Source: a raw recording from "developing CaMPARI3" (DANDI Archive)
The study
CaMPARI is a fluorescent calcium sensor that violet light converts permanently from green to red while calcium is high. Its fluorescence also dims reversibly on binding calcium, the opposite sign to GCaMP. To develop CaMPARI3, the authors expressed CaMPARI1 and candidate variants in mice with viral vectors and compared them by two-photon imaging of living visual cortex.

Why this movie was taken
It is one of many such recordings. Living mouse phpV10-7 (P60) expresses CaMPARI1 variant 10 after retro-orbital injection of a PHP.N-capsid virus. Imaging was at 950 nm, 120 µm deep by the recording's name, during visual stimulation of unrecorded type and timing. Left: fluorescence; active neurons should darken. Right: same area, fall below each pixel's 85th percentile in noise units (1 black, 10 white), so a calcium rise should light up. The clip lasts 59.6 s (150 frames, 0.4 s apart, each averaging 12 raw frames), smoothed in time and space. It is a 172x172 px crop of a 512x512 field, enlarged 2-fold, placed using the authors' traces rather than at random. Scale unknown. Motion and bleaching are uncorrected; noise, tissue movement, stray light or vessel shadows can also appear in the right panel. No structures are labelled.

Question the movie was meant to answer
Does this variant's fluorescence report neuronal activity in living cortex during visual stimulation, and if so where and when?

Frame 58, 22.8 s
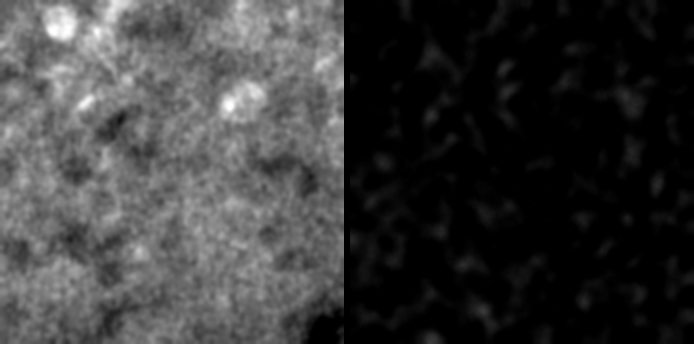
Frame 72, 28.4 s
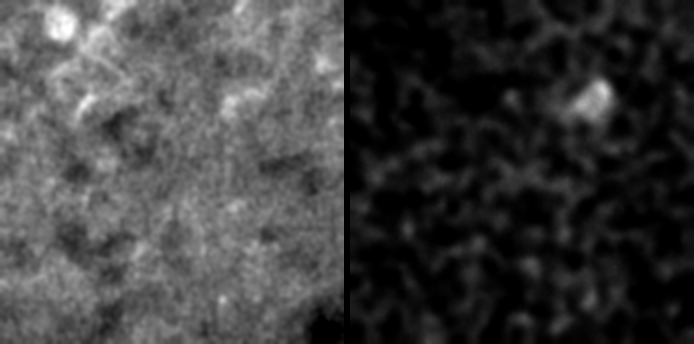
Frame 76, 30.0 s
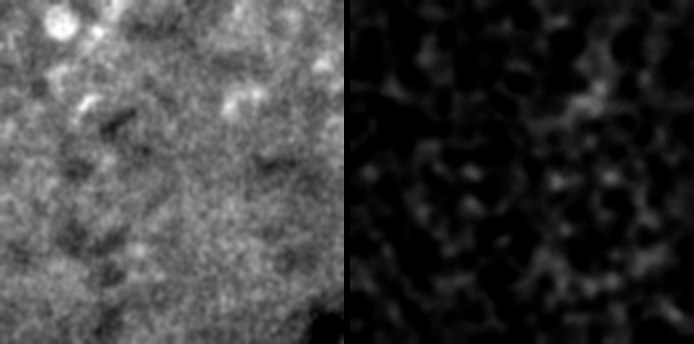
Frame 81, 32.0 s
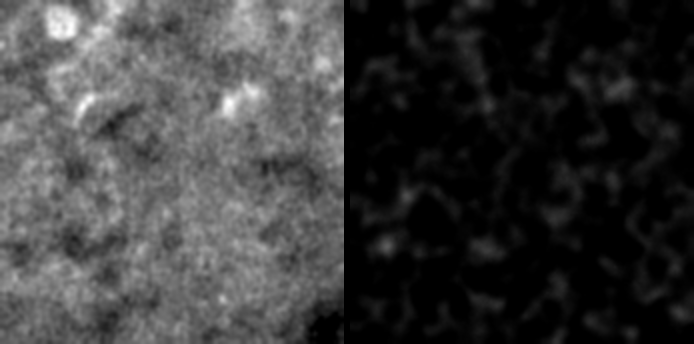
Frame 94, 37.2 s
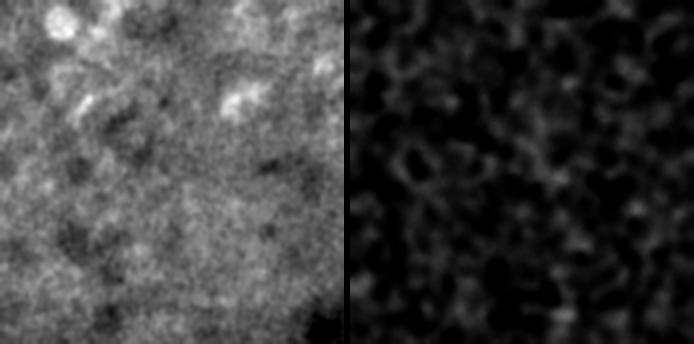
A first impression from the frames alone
One large, reversible, whole-soma dimming, with the other bright soma unaffected. By the notes' measurements, this soma loses nearly half of its brightness above neuropil between 28.0 and 28.8 s and recovers by about 31.2 s. The fall map shows a solid, cell-sized patch far stronger than anything else in the clip. CaMPARI is known to dim on binding calcium, so a burst of firing fits the sign, shape and reversibility. The compact soma stays bright, which excludes a uniform loss of light. An axial shift is not excluded, because a fine strand sharpens at the same moment. There is only one event, and the crop was placed using the authors' traces, so selection matters.

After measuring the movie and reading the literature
One neuron briefly dims, probably from a burst
In a living mouse's visual cortex, one nerve cell lost about 40% of its glow above the local background and recovered within about three seconds, most likely because it fired and its calcium sensor dimmed as expected, although a small tissue movement at the same moment could not be ruled out.

The tests that would settle the cause, a z-stack of this cell, a calcium-insensitive channel and the stimulus log, cannot be run here. What follows is one event in one cell.

The dimming itself is real. The neuron's bright C-shaped soma, measured above nearby neuropil, falls to 0.58 of baseline at 28.8 s and recovers with a time constant near 1.5 s. Both lobes and the paler interior fall together, and the cell keeps its shape at about 0.6 gain. The "nearly half" depends on neuropil subtraction; the uncorrected loss is 12%.

Of five bright structures measured, only this one dims; the other four keep 0.92 to 1.13 of their contrast. Sideways movement is below 0.1 raw pixel.

Three measurements count against a purely cellular change. The edge of the compact soma brightens at the same moment, to a degree matched in fewer than 1% of comparison windows. A fine strand sharpens weakly, and one weak surround component rises. A small axial shift may therefore coincide. It is unlikely to explain the loss: when the compact soma is brightest elsewhere in the clip, the rim stays at 91 or more, against 64 in the event, and it is no dimmer on average when the strand is sharp. Blur or lateral shift large enough would have badly weakened the compact soma. A larger, one-off axial shift is not excluded.

Three of five other movies contain a cell-sized reversible dimming, but in two of those three the surround also looks unusual at the peak, so only v18-2 is a clean repeat. A fourth has slower dips below threshold; the fifth has none.

Processing did not create the event, since it is in the left panel over several 12-frame averages. Temporal smoothing does blur its onset and recovery, the right panel's percentile baseline shows only falls, and the excerpt was chosen for its dip, so nothing follows about frequency.

A calcium rise from firing is the best explanation (about 80%; inference). The sensor's dimming is stated in the record. PMC9871923 recorded CaMPARI1 in mouse visual cortex at 950 nm and reported such falls in single neurons during gratings. One version of its protocol, eight directions, five repeats, 8 s each, lasts 320 s; this recording lasts 321 s at 30 Hz, so the protocol may match (inference). Stimulus drive is untested. Only the variant and delivery route differ, and no CaMPARI1 control is available, so this is expected sensor behaviour rather than a new finding.

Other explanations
1. Axial movement, alone or with calcium, about 15%. For: soma-edge brightening z 4.3 (under 1% of null), compact soma at its 97th percentile; strand z 1.9-2.2 at frames 72-73; surround component 8 at z 3.0. Against: in the brightest tenth of soma frames outside the event the rim is 95.9, lowest 90.6, against 63.9 in the event, and rim and soma are uncorrelated (r -0.01). In 6 strand-sharp frames outside the event the rim averages 94.7 against 94.5, though one (109) is the minor dip. Surround similarity 0.966 is inside its null of 0.964-0.970, and overall surround change is at about the 89th percentile. These tests sample only shifts that occur elsewhere in the clip; a larger one-off shift is not excluded. Blur or lateral shift is excluded more firmly: enough to mimic the rim would cut the soma to 0.62 or 0.51; it is 1.06.
2. Global light loss, below 1%: other bright structures keep their contrast.
3. Vessel or absorbing shadow, about 1%: the loss follows the cell outline.
4. pH change, reversible photoswitching or another non-calcium cause, about 3%: not tested by the pixels.
5. Noise, below 1%. Selection explains why a big dip is in this clip, not its existence.

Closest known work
Nearest: PMC9871923 (opened, passages read). Same: CaMPARI1 in mouse V1, 950 nm, 512x512 at 30 frames/s, fluorescence falls in single neurons during drifting gratings. The Figure 4A caption describes example traces and probably shows this phenomenon (figure not seen). Median peak response -0.105. Different: CaMPARI1 and CaMPARI2 injected locally, not variant 10 given systemically. The unsubtracted rim loss here is -0.122, similar in size, though definitions differ. Left as new: only the variant and delivery route.
PMC6202339 (opened, passages read): CaMPARI2 calcium traces in V1 during gratings; different variant.
PMC10570384 (opened, passages read): mentions CaMPARI's dynamic recording and a PHP.N vector; focuses on photoconversion.

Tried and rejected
Axial proxy from principal components of the surround: each carries only 3-4% of variance, mostly noise; they predict 93 against 55-78 measured, a weak test. My earlier statement that no valid location leaves its usual range was wrong for brightening; corrected in a check. The z 46 of a check came from the saturated dark corner and was removed. Dendritic dimming at frames 76-80: streaks at mottle level, not claimed. Matching this field to the 140 um movie: correlation 0.39 against 0.27-0.29, inconclusive. Stimulus locking: assuming 8 s cycles, events fall at phases 0.5 to 6.0 s; without a log, no conclusion.

